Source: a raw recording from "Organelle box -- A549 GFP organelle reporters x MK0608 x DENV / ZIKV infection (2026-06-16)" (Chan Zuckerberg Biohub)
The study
Live A549 human lung adenocarcinoma cells carrying one GFP organelle marker and one mCherry virus reporter are imaged with or without dengue or Zika virus, and with MK-0608 (blocks viral genome replication) or its solvent DMSO.

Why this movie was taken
It is one of 8 fields of well B1, uninfected with 30 µM MK-0608; other wells with this marker are uninfected with DMSO, or dengue-infected with either treatment. Nobody chose it for what it shows. Top left: GFP-SEC61B (endoplasmic reticulum marker). Top right: label-free phase, one plane. Bottom left: mCherry pAL40, a dengue infection sensor; from general knowledge, such sensors are anchored in the endoplasmic reticulum and enter the nucleus once cut by viral protease. Bottom right: merge, GFP green, mCherry magenta. Spinning-disk confocal, 0.353 µm per pixel. Only 4 frames, at 0, 6, 12 and 18 h after the first; cells can move, divide or detach unseen between them. GFP is a maximum projection that may miss part of the cells' depth; the mCherry projection is not stated. Fluorescence has gamma 0.7 and fixed contrast, and can saturate. No bleaching, drift or focus correction. Fields of one well may overlap.

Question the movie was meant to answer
Without virus but with the drug, what do the cells, the SEC61B marker and the sensor look like over 18 h, and does anything change?

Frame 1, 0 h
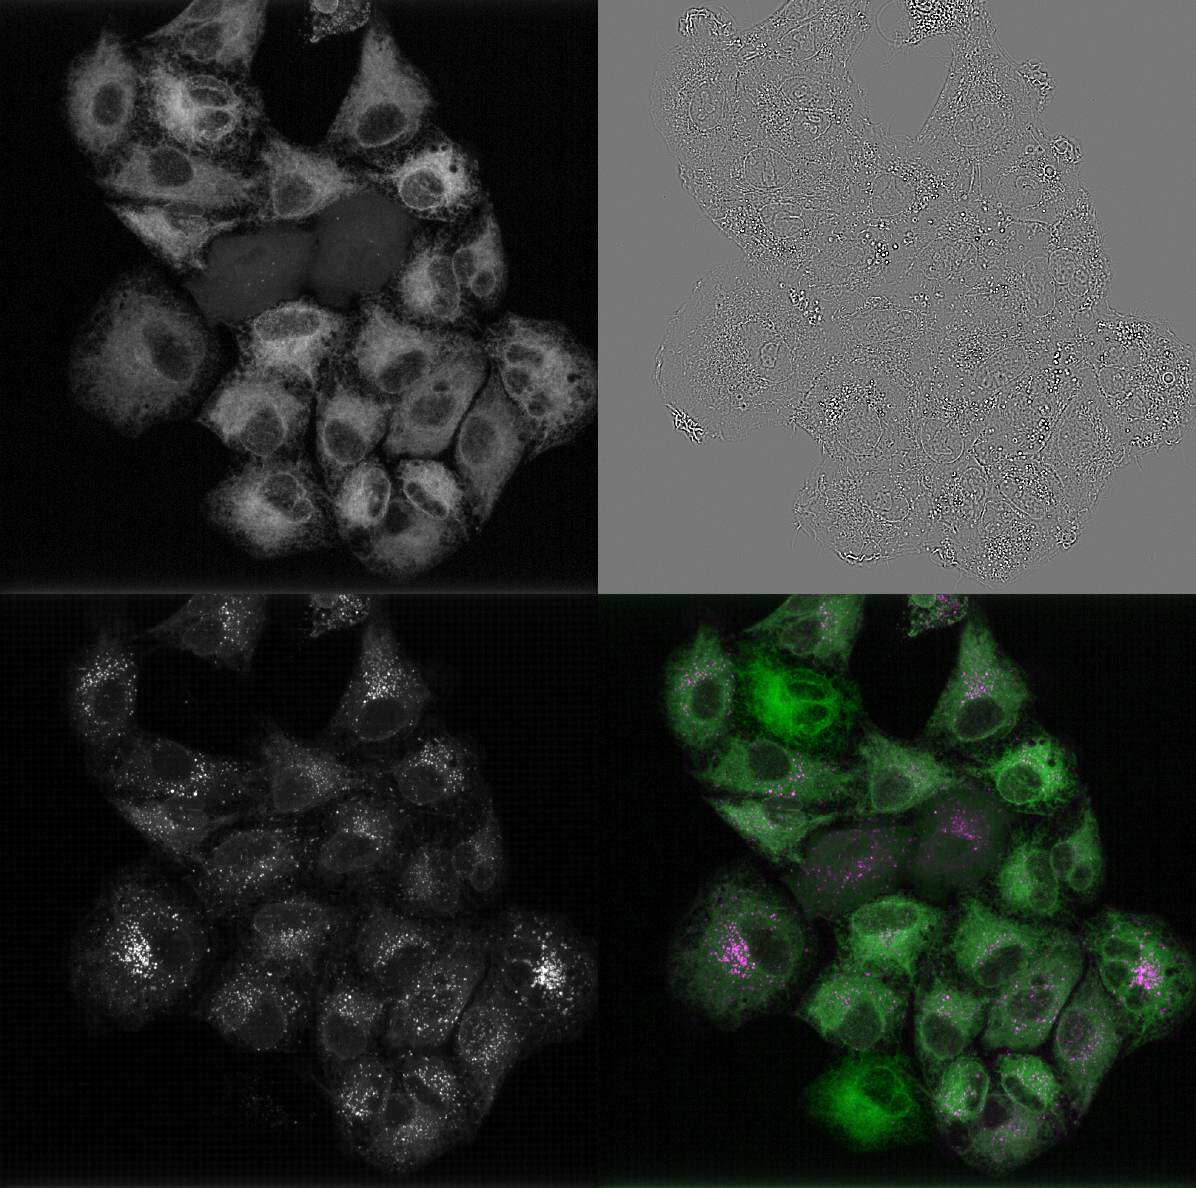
These A549 cells form an epithelial-like island with open edges, and each cell's endoplasmic reticulum (ER) is one continuous membrane system running from the nuclear envelope into the periphery. SEC61B, part of the translocon through which new proteins enter the ER, outlines nuclear rims, dense perinuclear sheets and a lacy network in the thin margins. Dengue and Zika replicate on ER membranes, and dengue protease should cut the sensor and send mCherry into nuclei, as in a similar ER-anchored reporter [PMC9640912]. MK-0608, a nucleoside analogue, targets the viral polymerase; with no virus here, the well tests whether the drug alone disturbs cells, ER or sensor.

At the start the cells are spread and attached, with no widespread ER collapse. The sensor gives faint cytoplasmic and nuclear-rim signal, while most nuclei stay darker than their surroundings, as expected if it is uncut. Its brightest signal is in puncta, often clustered beside the nucleus; these are probably lysosomes, where mCherry keeps fluorescing [PMC3931630], though aggregates are possible. Expression is a mosaic. Two adjoining central cells carry sensor, which faintly outlines their nuclear rims, but only dim, diffuse GFP without an ER pattern, so they probably have an ordinary ER that lacks the tag. Two others have a clear SEC61B network, one of them strong, and almost no sensor. A few cells have lobed or multiple nuclei. Drug effects cannot be judged from this one frame.

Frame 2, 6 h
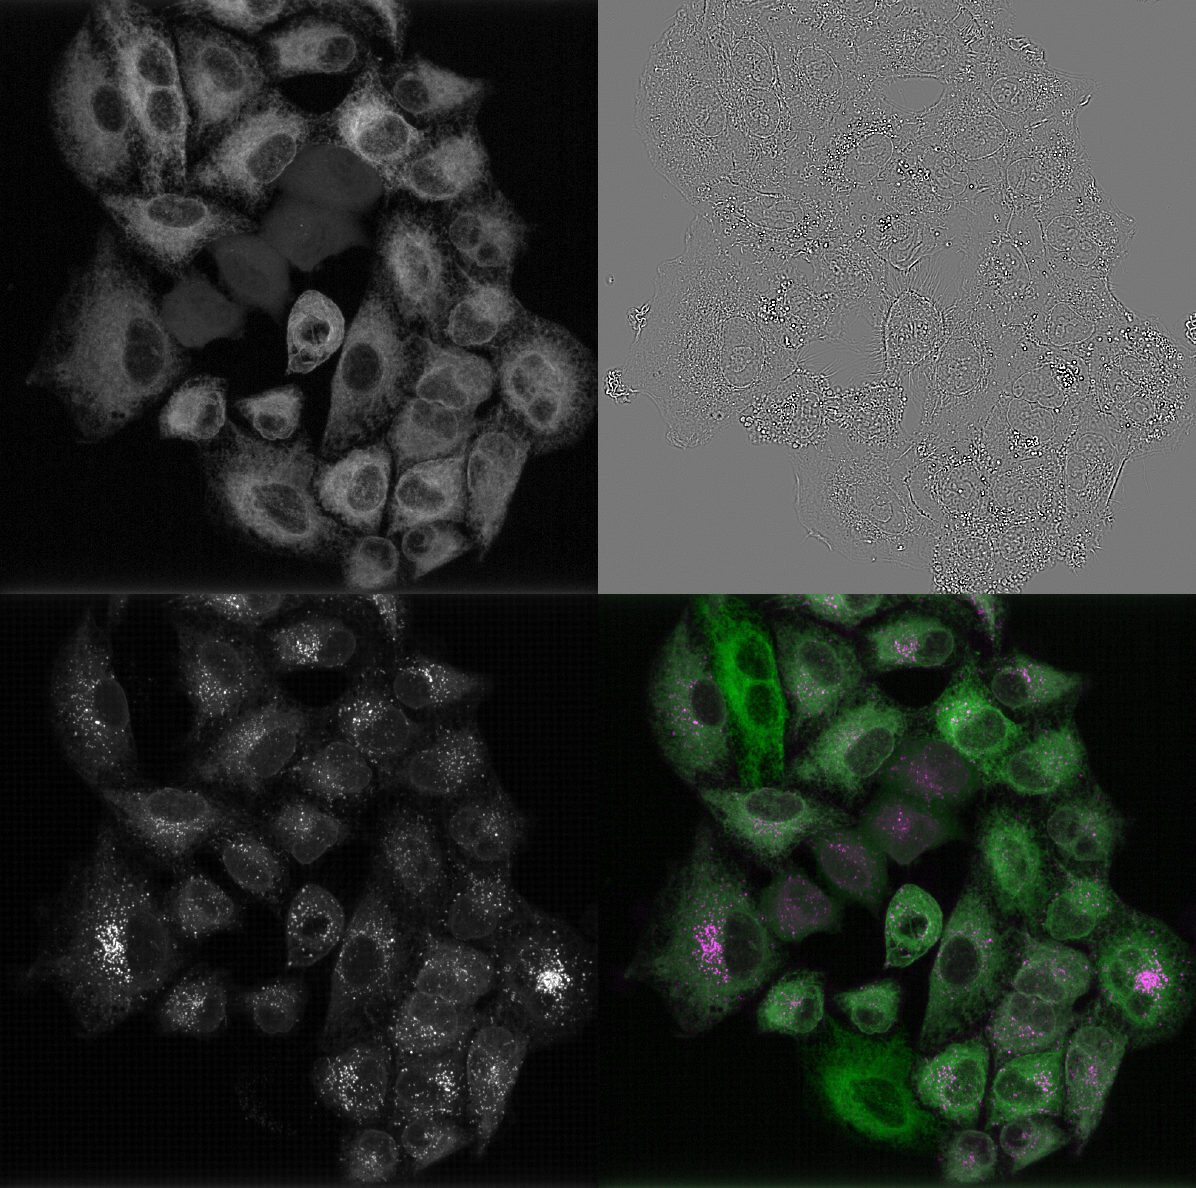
The island is growing and rearranging, so six more hours in MK-0608 without virus has not visibly arrested it. The two adjoining cells with dim, diffuse GFP have become a chain of four cells with the same signature and each about half the size (roughly 600 instead of 1,100 µm²), so both probably divided between frames. Inheritance of the pattern suggests stable loss or silencing of the SEC61B tag, not a damaged ER, since the sensor still marks their nuclear rims. Two small neighbours beside the sensor-poor cell at the lower margin may also be new daughters.

Next to the chain one cell has pulled in and rounded, leaving fine fibres to the substrate in phase. Its compact ER surrounds a centre poor in both SEC61B and sensor and crossed by thin strands. Mitotic cells clear ER from the spindle in this way [PMC13337110], so it is probably in mitosis; a dying cell is possible without a DNA marker. At the island's right side, next to the cell with the bright perinuclear cluster, an elongated cell now shows two overlapping nuclear outlines where one oval nucleus lay before. It may have divided its nucleus without separating, if it is the same cell.

Cells have also migrated, narrowing the upper notch while gaps open inside the island. Elsewhere nuclear rims and peripheral ER persist. The sensor stays mainly cytoplasmic and punctate, including both bright perinuclear clusters, with no widespread nuclear entry suggesting cleavage.

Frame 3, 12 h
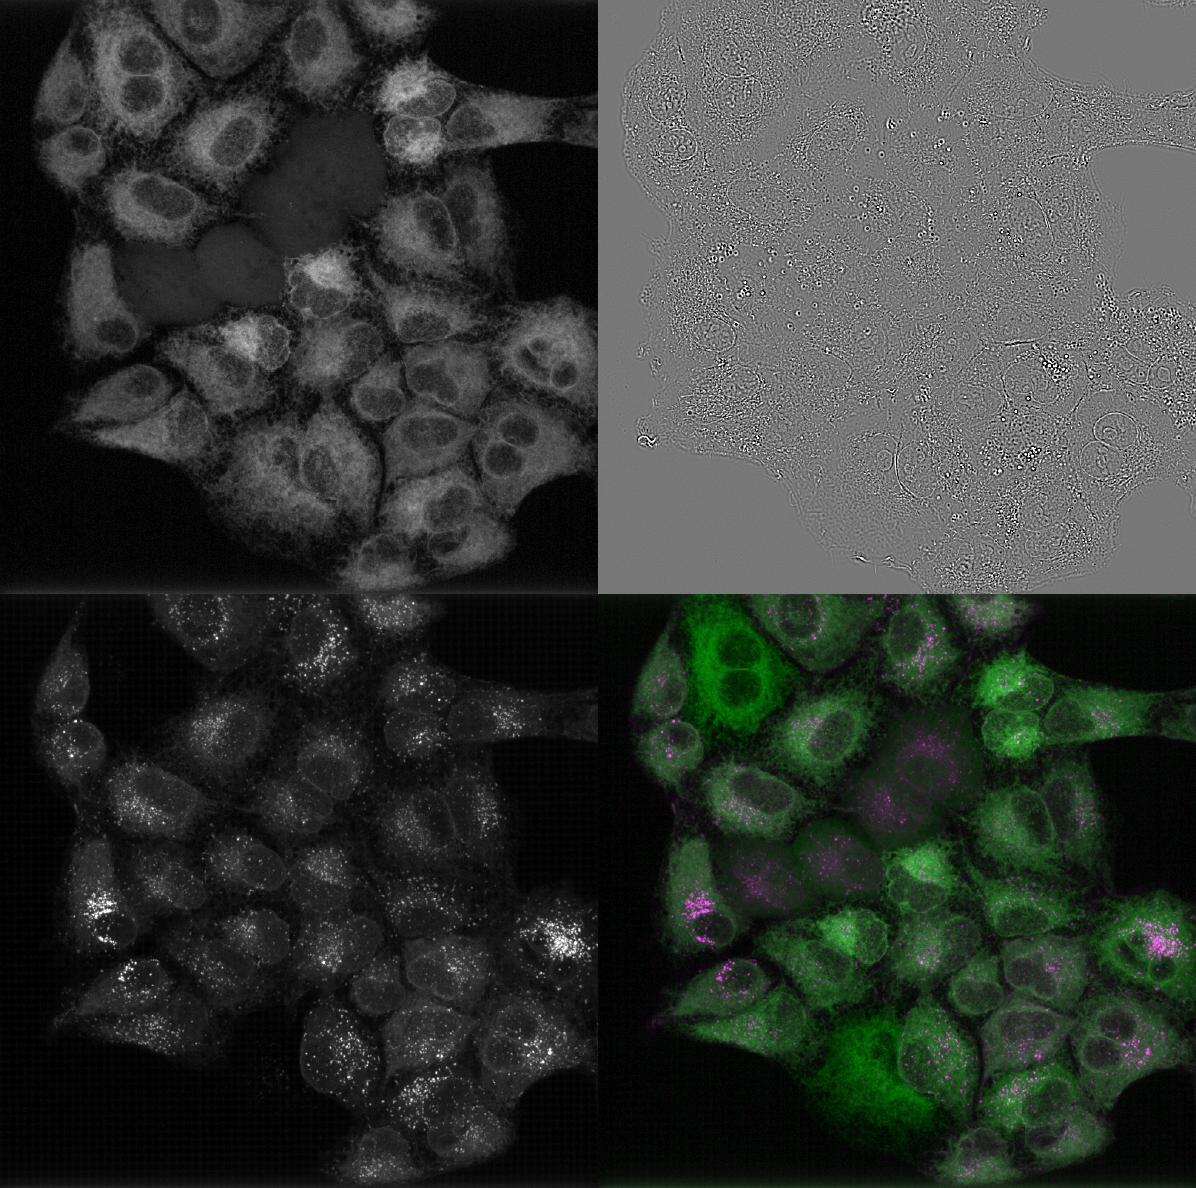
The island is still proliferating and closing its own gaps after 12 h in MK-0608, so uninfected cells tolerate the drug without obvious arrest. The rounded cell is gone, and two small cells with matching dense ER caps beside their nuclei lie nearby. They are probably its daughters, which favours the mitosis reading, though the division itself fell between frames. At the upper right, two close cells with strong SEC61B and ordinary sensor lie near where one such cell lay before, and look like further daughters. At the left edge, the large cell with the bright puncta has apparently given way to smaller cells; two carry bright puncta, so division may have shared them out.

Not every nuclear division seems to yield two cells. The right-side cell with overlapping nuclear outlines now shows two clear round nuclei in one shared cytoplasm, suggesting incomplete cytokinesis or a very late separation.

The four cells with dim, diffuse GFP have flattened, from about 2,400 to 3,400 µm² together, and kept that signature, supporting a stable, heritable pattern. Their spreading, with neighbours moving in, fills the inner gaps, while one cell stretches outward toward cells beyond the right edge of the view.

Nuclear rims and lacy ER persist. The sensor remains cytoplasmic and punctate, with no clear nuclear accumulation, as expected without viral protease.

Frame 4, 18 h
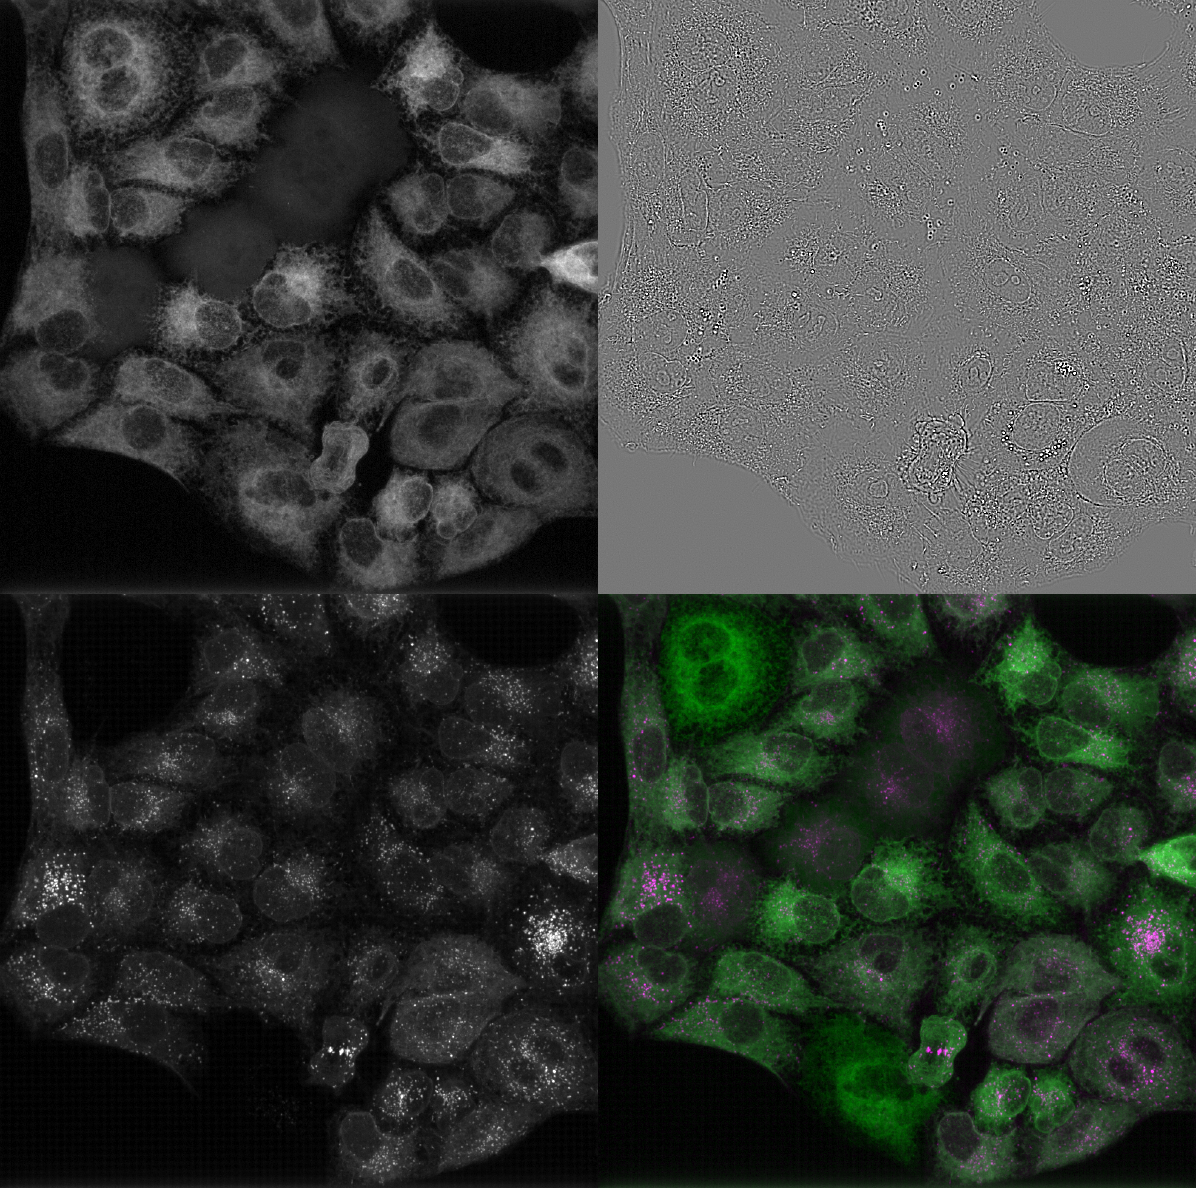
The island is still dividing and spreading after 18 h in MK-0608, with cells covering about 85% of the field against 74% six hours earlier, so no drug-induced arrest is visible. Beside the sensor-poor, SEC61B-positive cell at the lower margin, a broad cell with scattered puncta has been replaced by a small hourglass-shaped one about 25 µm long, knobbly in phase, with fibres to the substrate. It is probably that cell in cytokinesis: ER fills the outer part of both lobes, an ER-poor core runs between them through the waist, and the brightest sensor puncta sit at the waist. Surface blebs also fit a shrinking, dying cell, which stays possible without a DNA marker. Close pairs of small cells at the left side and lower margin are probably new daughters.

The upper-right pair with strong SEC61B has moved apart as two separate cells, as daughters would, and the two cells with ER caps have separated slightly and keep their caps. By contrast, the sensor-poor binucleate cell and the right-side cell with two round nuclei each still hold both, so these are lasting binucleate cells, not late-separating daughters. The four dim-GFP cells persist undivided and spread further. Cells now occupy much of the right-hand notch, and a compact cell with the brightest SEC61B in the field has entered there from outside the view.

ER networks and nuclear rims persist, and the sensor remains mainly cytoplasmic and punctate, giving no sign of cleavage without virus.

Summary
These A549 cells form a migrating, dividing island, each with a continuous ER marked by SEC61B and a sensor that should stay out of the nucleus unless viral protease cuts it. At 0 h the cells were spread, with SEC61B in nuclear rims, perinuclear sheets and peripheral networks. Sensor signal was faint in the cytoplasm and bright in puncta, probably lysosomes. By 6 h two adjoining cells with dim, diffuse GFP had become four, and a nearby cell had rounded up, probably in mitosis. By 12 h that cell was gone and two cells with matching ER caps lay near its site, while spreading neighbours filled most inner gaps. One right-side cell went from one nucleus at 0 h to two by 12 h and kept both. By 18 h a compact hourglass-shaped cell was probably in cytokinesis. Cells in view rose from about 25 to 32, 36 and 43, counted by eye, and their cover from 58 to 64, 74 and 85% of the field. Divisions are inferred from before-and-after frames, and some extra cells migrated in. ER networks persisted and the sensor stayed largely cytoplasmic and punctate throughout.

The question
All four frames show attached cells, ordinary ER networks and nuclear rims, and a sensor without clear nuclear accumulation. What changes is the population: cells increase, rearrange and close gaps in every interval, with cover growing most after 6 h. Thus 30 µM MK-0608 causes no obvious arrest, widespread death or ER collapse here. Comparison fields support this. Two uninfected DMSO fields went from 57 to 94% and 49 to 92% cover, and a second field of the drug well from 59 to 96%, so no large slowing is evident, though four fields cannot exclude a small one. The sensor can respond: in a dengue-infected DMSO field most nuclei were flooded with mCherry by 18 h, unlike any nucleus here. Six-hour gaps, projection and possible saturation would hide brief or small effects.

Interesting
1. Two cells with dim, diffuse GFP probably produced four with the same pattern, while keeping ordinary sensor puncta and nuclear rims. The signal also covers their nuclei, suggesting soluble GFP or autofluorescence rather than ER-bound SEC61B. Similar cells occur in both DMSO fields, one with a group of two that also became four, so the drug is not needed. Heritable tag loss or silencing is likely; the cause is unknown. Sorting these cells, sequencing the tag and staining SEC61B would test it.

2. Sensor puncta line up across the waist of the 18 h hourglass cell. They could be lysosomes gathered near the cleavage furrow or squeezed there by its shape; a dying cell is possible. I have low confidence from one frame. LysoTracker or LAMP1, a DNA dye and imaging every few minutes would tell.

3. The sensor-poor binucleate cell and the bright-puncta cell with lobed or multiple nuclei at the right edge apparently persist undivided for 18 h, and a neighbour of the latter seems to become binucleate during the movie, perhaps by failed cytokinesis. They may be polyploid or slow-cycling. Multinucleate cells also occur in the DMSO fields, so this need not be a drug effect. My confidence is moderate for persistence, low for cause. DNA content, a cell-cycle reporter and counts of binucleate cells across drug and DMSO wells would test this.

